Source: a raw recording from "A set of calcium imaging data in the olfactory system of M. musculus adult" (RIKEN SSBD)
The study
In vivo two-photon GCaMP imaging of the adult mouse olfactory system, from sensory neurons to mitral/tufted cells, comparing activity during nasal airflow (natural breathing, artificial sniffing or continuous flow) and during odors at several dilutions.

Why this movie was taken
It is one trial of a series on mechanosensory (airflow) responses, not chosen for what it shows. It films olfactory sensory neuron cell bodies in the olfactory epithelium of a living mouse; the site and an unnamed odor are inferred from a folder name. GCaMP (variant not recorded) brightens when calcium rises. Artificial sniffing is inferred at one cycle per 0.6 s. Stimulus times are not recorded; odor onset near 49 s is only inferred, from signal timing in sampled trials of the series. Both panels show the same 509 x 24 µm strip, 0.66 µm per displayed pixel. Top: fluorescence in gray. Bottom: dF/F against the 42-47 s mean (black no change; red, yellow, white increasing; blue, cyan decreasing), with 3 µm blur. There are 282 frames, 0.106 s apart, each averaging 3 scans, covering 30.0-59.8 s of a 60 s recording. Motion and bleaching are uncorrected; airflow may move the tissue.

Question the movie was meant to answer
Does calcium in these cell bodies change during artificial sniffing or around the inferred odor time, and if so when and in which cells?

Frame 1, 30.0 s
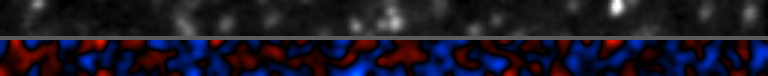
Olfactory sensory neurons sit in the epithelium as bipolar cells: a dendrite reaches the mucus and carries cilia, the soma lies below, and an axon runs to the olfactory bulb. From other work, each mature neuron typically expresses one odorant receptor. Binding activates Golf and adenylyl cyclase 3, and cAMP opens cyclic nucleotide-gated channels. Calcium entry then opens chloride channels, the cell depolarises and fires, and voltage-gated channels probably supply much of the calcium that GCaMP reports in the soma. Some of these neurons also respond to pressure, apparently through the same cAMP cascade, so airflow alone could excite them. The trial asks whether sniffing, at about one cycle per 0.6 s, moves somatic calcium, and which cells respond around the inferred odor time.

At 30.0 s the strip appears to be near its later baseline. A scatter of rounded, soma-sized spots stands out against dim tissue, one much brighter than the rest; that could mean higher resting calcium or simply more GCaMP. The dF/F map mixes small rises and falls in patches that do not clearly follow the somata, which fits noise or slight tissue movement better than coordinated activity. A single frame cannot show whether any cell follows the sniff cycle.

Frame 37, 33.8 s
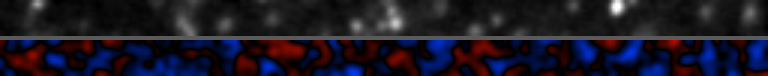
The sensory neurons stay close to rest over these 3.8 s, with no somatic calcium rise that builds and holds. The same cell bodies keep nearly the same relative brightness, including the brightest one, so its signal is steady rather than a transient caught at its peak. In the central cluster, dF/F rises slightly around one soma at 30.6-31.3 s but is weak again by 31.9 s, no larger than the flicker elsewhere.

One edge of the brightest cell stays raised through most of the interval, often with a dip on its other side. That pairing suggests the cell sits slightly displaced from its position in the later baseline, rather than a change in its calcium.

This does not rule out airflow responses: the moments compared are about 0.64 s apart, close to the inferred sniff period, so they sample only part of the cycle. GCaMP's slow decay would also smooth small sniff-locked rises.

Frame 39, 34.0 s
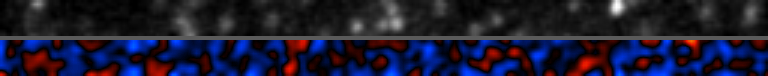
The sensory neurons show no convincing calcium response over these 0.2 s. Several somata, including those in the central cluster, look slightly dimmer and softer by 34.0 s, and more of the strip falls below baseline. A shared dip this quick is unlikely to mean that many neurons cleared calcium together: they were already near rest, and GCaMP usually lets go of calcium more slowly. A small shift of the tissue out of focus, perhaps driven by airflow, or noisier sampling would explain it better.

The stronger dF/F rises at 34.0 s lie mostly in dim tissue between somata, where little baseline signal makes small fluctuations look large. They were not building at 33.9 s, so they do not identify responding cells. The interval covers only about a third of the inferred sniff cycle, too little to test for rhythmic airflow responses.

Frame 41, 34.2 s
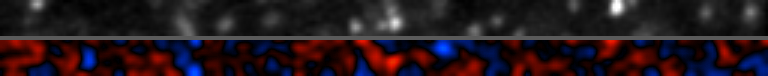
The tissue probably moves slightly here, with no clear calcium response in the sensory neurons. Between 34.1 and 34.2 s the strip flips from mostly below baseline to mostly above it, in dim tissue between somata as well as over cells. The neurons do not change together: one soma in the central cluster brightens, while a faint neighbour beside the cluster almost fades out and leaves a compact dip, and the elongated profile nearer one end of the strip also has dips along it. Opposite changes in adjacent cells within 0.1 s fit some somata moving into focus and others out of it. GCaMP usually decays too slowly for the faint cell's loss to be calcium clearance.

The quick reversal supports the earlier reading that the 34.0 s dip was not calcium leaving many cells. Airflow could drive such movement, but without sniff times that is a guess. The brightening central soma could hold a small calcium rise, which would have to outlast this one frame to be convincing.

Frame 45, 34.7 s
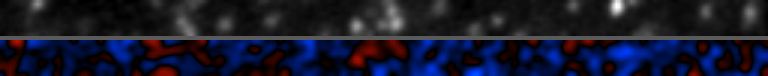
The sensory neurons still show no lasting somatic calcium rise, and this half second strengthens the case for tissue movement. The faint neighbour beside the central cluster stays dim at 34.3 s, then is visible again by 34.5 s as its compact dip weakens. A cell that fades and returns this fast has more likely left and re-entered the focal plane than cleared and regained calcium.

The central soma that brightened at 34.2 s fades over the next frames, so its possible calcium rise did not hold. At 34.7 s dF/F is raised along one side of the cluster and lowered on the other, which resembles cells sitting off their baseline position. The deepening dip beside the brightest soma lies mainly in dim tissue.

Most of the strip falls below baseline from 34.5 s, as it did at 34.0 s. That spacing is close to the inferred sniff period, so airflow may be moving the epithelium, but one repeat cannot establish a rhythm.

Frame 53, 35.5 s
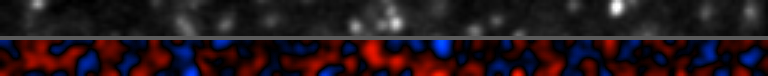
The epithelium is probably shifting in time with the inferred sniff cycle, while the sensory neurons show no separate, lasting calcium rise. Most of the strip climbs from below baseline at 34.7 s to a mixed or raised state by 34.8-35.0 s, falls again at 35.1-35.2 s, and is mostly raised at 35.5 s. With the earlier dips near 34.0 and 34.5 s, the low phases now recur about every 0.55-0.6 s, which makes a rhythm more likely than it was after one repeat.

Cell shapes follow a similar course. The central cluster's brightest soma is compact at 35.0 s, softer and joined to its neighbour at 35.2 s, then compact again at 35.5 s. Such reversals, shared with dim tissue, fit airflow-driven movement better than calcium, since GCaMP usually decays more slowly. Small sniff-locked calcium rises in the cluster could still lie beneath the movement.

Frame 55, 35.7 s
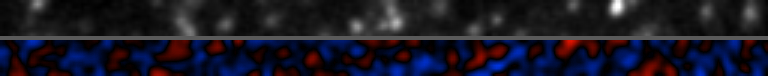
The epithelium enters another low phase on schedule, supporting rhythmic tissue movement, while the sensory neurons still show no lasting calcium rise. Most of the strip slides from raised at 35.5 s through a mixed state to below baseline at 35.7 s, about 0.55 s after the last dip. The central cluster's raised dF/F fades with it, and its brightest soma softens toward the neighbour above, as at 35.2 s.

Two structures run against this trend. The faint neighbour beside the cluster has a strong dip at 35.5-35.6 s that is largely gone at 35.7 s, and the elongated profile loses much of its dip, with raised signal along its upper part. Both also dipped at 34.2 s, when the strip was raised. They probably lie at a slightly different depth and come into focus as others leave it. Cells rising with opposite phase calcium cannot be excluded, but the speed favours movement.

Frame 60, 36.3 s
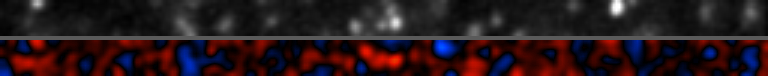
The epithelium completes another cycle from low to raised signal, again with no lasting calcium rise that singles out a sensory neuron. Most of the strip stays below baseline through 35.9 s, turns mixed at 36.0-36.2 s and is widely raised at 36.3 s, dim tissue included. This recovery is slower than the flip at 34.2 s and reaches its raised state about 0.8 s after the last one. Single cycles therefore vary, but the average spacing since 33.8 s is still close to 0.6 s, the inferred sniff period. A second, slower movement, perhaps the animal's own breathing, could shift individual peaks.

The central cluster gains dF/F from 36.0 s and is among the most raised areas at 36.3 s, when its brightest soma is compact again. That gradual build could include a small calcium rise, but the cluster also brightened in earlier raised phases. The faint neighbour and the elongated profile dip as the cluster rises, repeating the opposition seen at 34.2 and 35.5 s. This repeat strengthens the idea that these cells lie at different depths and swap focus as the tissue moves.

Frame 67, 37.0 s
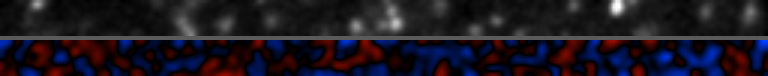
The epithelium keeps moving in near-sniff rhythm, and the central cluster's gradual gain before 36.3 s now looks less like calcium. Its raised dF/F collapses within 0.1 s at 36.4 s, as its brightest soma softens and most of the strip falls below baseline. GCaMP usually decays too slowly for that, so these neurons more likely slipped partly out of focus.

The strip is mixed by 36.6 s, and the cluster regains a weaker rise along its lower side at 36.8-36.9 s, which shrinks by 37.0 s as much of the strip dips again. These low phases sit about 0.6 s apart, extending the earlier spacing even though the raised phases vary in strength.

The faint neighbour reappears as the cluster dims, then dips again at 36.8-36.9 s. The elongated profile rises alongside the cluster at 36.8 s, so its opposition is less consistent than I suggested. A small sniff-locked calcium signal remains possible, but no neuron shows a lasting rise.

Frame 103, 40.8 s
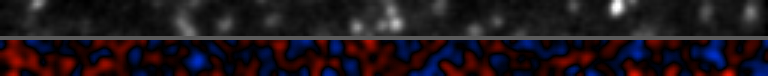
The sensory neurons remain near rest over these 3.8 s, with no soma building a calcium rise that lasts. The brightest cell and the central cluster keep much the same brightness and arrangement. The cluster's small swings stay within its earlier range. The faint neighbour fades with a dip at 37.6 s and is visible again by 38.3 s, as it did before, so a change of focus remains the likelier cause.

The epithelium keeps its movement at the sniff period. Across somata and dim tissue together, the signal still cycles about every 0.6 s, about as strongly as at 30-34 s; raised peaks at 39.0, 39.6 and 40.4 s show it best, while the cycles before 38.5 s are weaker and less even. A second, slower rhythm near 0.68 s, perhaps the animal's own breathing, may add to and subtract from the sniff movement. Airflow through the nose probably drives the regular part mechanically. A calcium signal of the same period could hide beneath it, but no soma stands out from the dim tissue as an airflow-responsive neuron would. The strongest late rise lies in dim tissue at one end and identifies no responding neuron.

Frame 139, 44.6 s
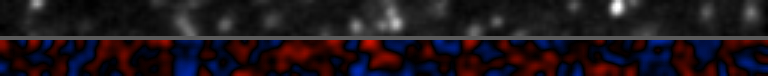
The sensory neurons stay at rest through these 3.8 s, and no soma starts a calcium rise that builds and holds. The brightest cell, the central cluster and the paired cells near one end keep nearly the same fluorescence and arrangement. The elongated profile dips at 44.6 s without changing shape, much as it has before.

A raised patch inside the central cluster flashes at 44.0 s, is gone in the next frame and flashes again at 44.6 s. It lies mostly in the dim gap between somata, and its return after one sniff period fits tissue movement rather than held calcium.

From 42 s these frames belong to the dF/F baseline itself, so calcium held steadily high by ongoing airflow would be counted as rest and largely hidden. Most cells have kept their fluorescence since 30 s. The faint neighbour and the lower part of the elongated profile have instead brightened gradually by roughly a tenth, while the central cluster and the brightest cell have shifted by a fraction of a micron, so slow drift through focus is more likely than a creeping rise in calcium. This quiet stretch gives a useful reference for the inferred odor time near 49 s.

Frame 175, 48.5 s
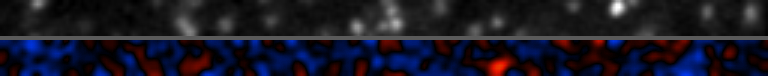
One sensory neuron, in the pair of cells between the central cluster and the brightest cell, may be starting a calcium rise, while the others stay near rest. A compact dF/F rise appears along its lower side at 48.5 s, the strongest signal near a soma in this interval; only a weak raised patch lay there at 47.8 s. Its fluorescence hardly changes and the rise sits off the soma's centre, so a small shift or noise could also produce it. A real response should outlast this frame and spread over the soma. Its timing, just before the inferred odor onset near 49 s, is suggestive, but that onset is too uncertain to assign a cause.

The tissue keeps moving at the sniff period. The strip is low at 46.5, 47.2, 47.8 and 48.5 s but widely raised between, most clearly at 46.8, 47.4 and 48.0 s, so there is no steady loss of signal from drift, bleaching or calcium clearance. One soma at the edge of the central cluster brightens by about a tenth for some 0.3 s around 46.0 s and then fades; that brief rise could be a small spontaneous calcium event, but noise or movement is as likely.

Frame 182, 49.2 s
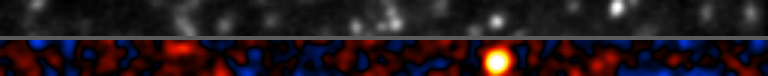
One sensory neuron, in the pair between the central cluster and the brightest cell, mounts a clear calcium response, and a second, weaker response begins elsewhere. The first neuron's dF/F strengthens over the soma from 48.5-48.6 s and is still growing at 49.2 s, when it has reached nearly half its final height and the cell body is plainly brighter in raw fluorescence without changing place. Its pair partner and the brightest cell stay nearly constant, which argues against tissue movement.

The climb lasts about one inferred sniff cycle without an obvious dip, as expected if repeated firing brings in calcium faster than the cell clears it, with GCaMP smoothing the steps. An odor matching this cell's receptor is the likeliest trigger, since most neighbours stay quiet. The rise slightly precedes 49 s, but that onset is itself inferred from signal timing. Three repeat trials of this field show the same cell starting at nearly the same moment, which makes spontaneous firing unlikely; a change in airflow at odor onset remains possible.

A soma-sized spot at the upper end of the elongated profile also steps up, from 48.8-48.9 s, to about 15% dF/F by 49.1 s, while the lower part of the profile barely changes. It is probably a second, weaker responder lying over or beside the profile; it repeats at the same time in the other trials, which random drift would not do.

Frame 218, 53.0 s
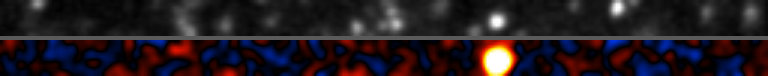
The responding neuron builds and then holds high calcium for almost 4 s, so the climb at 49.2 s was the start of a sustained response. The climb pauses at about 49.3-49.5 s and resumes, which may reflect calcium arriving sniff by sniff, although movement contributes. The soma reaches about 80% of its maximum at 50.5 s, 90% by 51.1 s and its peak near 52-52.4 s, and has lost only about 5% by 53.0 s, while its pair partner remains near baseline. GCaMP would normally have begun to fade had calcium entry stopped, so the neuron is probably still being driven through most of this stretch, perhaps by odor renewed with each sniff. The dF/F map is clipped at white, but the raw fluorescence shows this course.

The rise at the upper end of the elongated profile is a second response. It stays in one soma-sized place, plateaus near 15% dF/F from about 49 to 52 s and falls to about 10% by 53 s, while the lower part of the profile changes little. It is smaller, and begins to fade sooner, than the first response, as a more weakly driven or faster-adapting neuron might. A very dim spot above the outer soma of the central cluster also rises slightly; this is near the noise here, but the same spot brightens more clearly in repeat trials. The other somata show no lasting rise, which favours a cell-selective odor response over a general effect of airflow.

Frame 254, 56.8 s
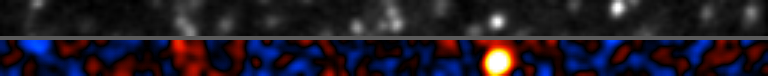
The responding neuron steadily loses calcium but remains far above rest about 8 s after its climb began. Its raw signal falls from about 95% of peak at 53.0 s to 83% at 54.9 s and 70% at 56.8 s, and the clipped core of its dF/F shrinks, a decline much slower than the rise. The brightest cell loses only a few percent over the same period, so bleaching does not explain the fall. Calcium entry is probably weakening as the odor fades or the neuron adapts; in olfactory neurons, calcium-calmodulin inhibits the cyclic nucleotide-gated channels [PMC7198493]. Slow somatic clearance could also prolong the signal, so its persistence does not prove that odor is still present.

The second responder, at the upper end of the elongated profile, stays raised at about 8-10% dF/F, well below its 15% plateau. The rise that now appears along the lower part of the profile is a different change: that part has brightened gradually since 30 s and had no step near 49 s. Meanwhile the cell at the strip's near end dims, and a dip along the upper edge of the brightest cell marks a shift of about 0.3 µm. Slow tissue drift probably explains these gradual changes together, though not the second responder's abrupt onset.

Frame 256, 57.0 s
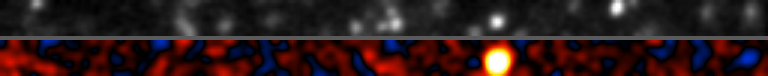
The responding neuron keeps its calcium high while the tissue around it probably makes another quick, sniff-like shift. In 0.2 s most of the strip goes from mixed or below baseline to above it, dim tissue between somata included, as at 34.1-34.2 s. No odor response would be expected to raise cells and background together this fast. The responding soma stays compact and its clipped dF/F core barely changes, so its large signal is not produced by this movement. The interval is too short to add to the slow decline.

The elongated profile's rise weakens and breaks up by 57.0 s even as the strip rises, and the deep dip at the cell near one end largely disappears. Both reverse too quickly for GCaMP to be following calcium, so fast focus changes and noise ride on the second responder's lasting rise and on the slower drift. The strongest new rise lies in dim tissue at that same end and identifies no responding neuron.

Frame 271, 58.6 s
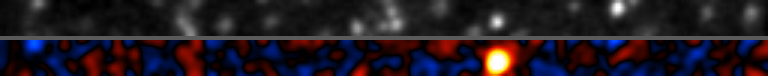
The responding neuron continues to lose calcium slowly, but stays far above rest about 10 s after its climb began. By 58.6 s its raw signal is near 60% of its peak, down from about 70% at 56.8 s, and the clipped dF/F core is a little smaller. Calcium entry has probably weakened without stopping, or clearance from the soma is slow. Its pair partner and the central cluster show no lasting rise, so the response remains selective.

The second responder, at the upper end of the elongated profile, is still raised at about 7-8% dF/F, roughly half its early level. The profile as a whole looks strongest near 57.5, 58.0-58.1 and 58.5-58.6 s, when dips also deepen at the cell near one end. That recurrence near the sniff spacing favours tissue movement riding on the second neuron's decaying calcium and on the gradual brightening of the profile's lower part, which is probably drift.

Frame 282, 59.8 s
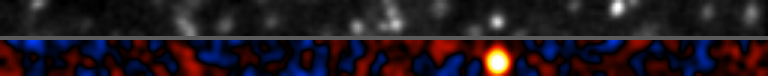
The responding neuron keeps losing calcium slowly and has not returned to rest when the movie ends, about 11 s after its climb began. Its signal is still a little over half its peak, and the clipped dF/F core is slightly smaller, continuing the earlier decline. Weakening entry or slow clearance could each explain this, and without the odor's end time the movie cannot separate them.

The tissue makes another brief shift: most of the strip is raised at 59.0-59.1 s, then mixed by 59.2-59.3 s. The upper end of the elongated profile stays raised in both phases, whether the dip at the end cell is absent or deep, as expected if a second neuron's calcium has fallen but not returned to rest. The lower part of the profile and the faint neighbour between the central cluster and the responding pair are also weakly raised; both have brightened gradually since the start, so drift is likelier there than a response.

Overall, one neuron responds strongly and a second weakly near the inferred odor time; the tissue moves with the inferred sniff cycle, but no convincing sniff-locked calcium was resolved.

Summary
Olfactory sensory neurons bind odorants on their cilia. A cAMP cascade opens cation and then chloride channels, and the resulting depolarisation and firing bring calcium into the soma, where GCaMP reports it. From other work, each mature neuron typically expresses one receptor, and some receptors also sense mechanical stimuli through the same cascade [PMC7198493].

From 30 to about 48 s, no neuron built a lasting calcium rise. Brief changes shared by somata and dim tissue, opposite changes in neighbouring cells and a small sideways shift of the strip fit movement through focus better than calcium. This movement recurs every 0.6 s, the inferred sniff period, with the same phase in three repeat trials of this field, so airflow probably drives it. A weaker, slower rhythm, perhaps breathing, makes single cycles uneven.

At 48.5 s, one neuron between the central cluster and the brightest cell began to respond. It reached half its height by 49.3 s, peaked near 52-52.4 s and then declined slowly, to about 70% of peak at 56.8 s and a little over half at 59.8 s. A second, much weaker response began at 48.8-48.9 s in a soma-sized spot at the upper end of the elongated profile, held about 15% dF/F until about 52 s and fell to half of that by the end. The first neuron's pair partner and most other somata stayed near baseline, so the response was cell-selective and probably odor-driven.

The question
The movie answers this partly. Calcium clearly changes in one neuron around the inferred odor time: the rise starts at 48.5 s, is plain in raw fluorescence by 49.2 s, and persists through 53.0 and 59.8 s. Frames at 30.0, 34.7 and 40.8 s show the same cell near rest. A second cell responds weakly from 48.8-48.9 s. Both start at nearly the same moment in all four trials, so they are tied to a timed stimulus rather than spontaneous. An odor cause is likely but unproven, because no stimulus record exists and an airflow change at odor onset could coincide.

For sniffing, the answer is unresolved. Fluorescence does cycle with the inferred sniff period, but by only about 1-5% in somata, in dim tissue as well, and with opposite sign in the faint neighbour, as movement would produce. The strong responder ripples by about 2% both before and during its response. Small sniff-locked calcium could hide beneath this, and airflow that kept calcium steadily raised would be absorbed into the 42-47 s baseline. In other work, clean-air inhalation excited only 1 of 72 sensory-axon glomeruli [PMC6597857], so a strip of a few dozen cells or fewer might hold none.

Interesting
1. The strong responder stays high for about 11 s, fading with a time constant near 11 s after 53 s, while the brightest cell loses only a few percent. Continued odor, incomplete adaptation or slow somatic clearance could explain this. The persistence is certain, its cause is not. Timed odor pulses of different lengths, with odor concentration monitored and firing recorded, would separate them.

2. The brightest cell at rest never responds, whereas the responder was inconspicuous beforehand. The bright cell may express more GCaMP, hold high resting calcium, or carry a receptor that does not match this odor. I am confident of the contrast but not of its meaning. An odor panel, forskolin and a calcium-independent reference fluorophore or lifetime imaging could test it.

3. The upper end of the elongated profile starts about 0.3 s after the strong responder and fades sooner. Confidence in a stimulus-locked rise is high, because it has an abrupt onset, stays in place and repeats in every trial; the profile's lower part instead brightens gradually from 30 s, probably by drift. The spot may be a weakly tuned neuron, a responder partly out of focus, or a supporting cell. A third, very dim spot above the central cluster's outer soma is near the noise here but brightens more clearly in repeat trials. Volumetric imaging, cell-type markers and an odor dilution series could decide.

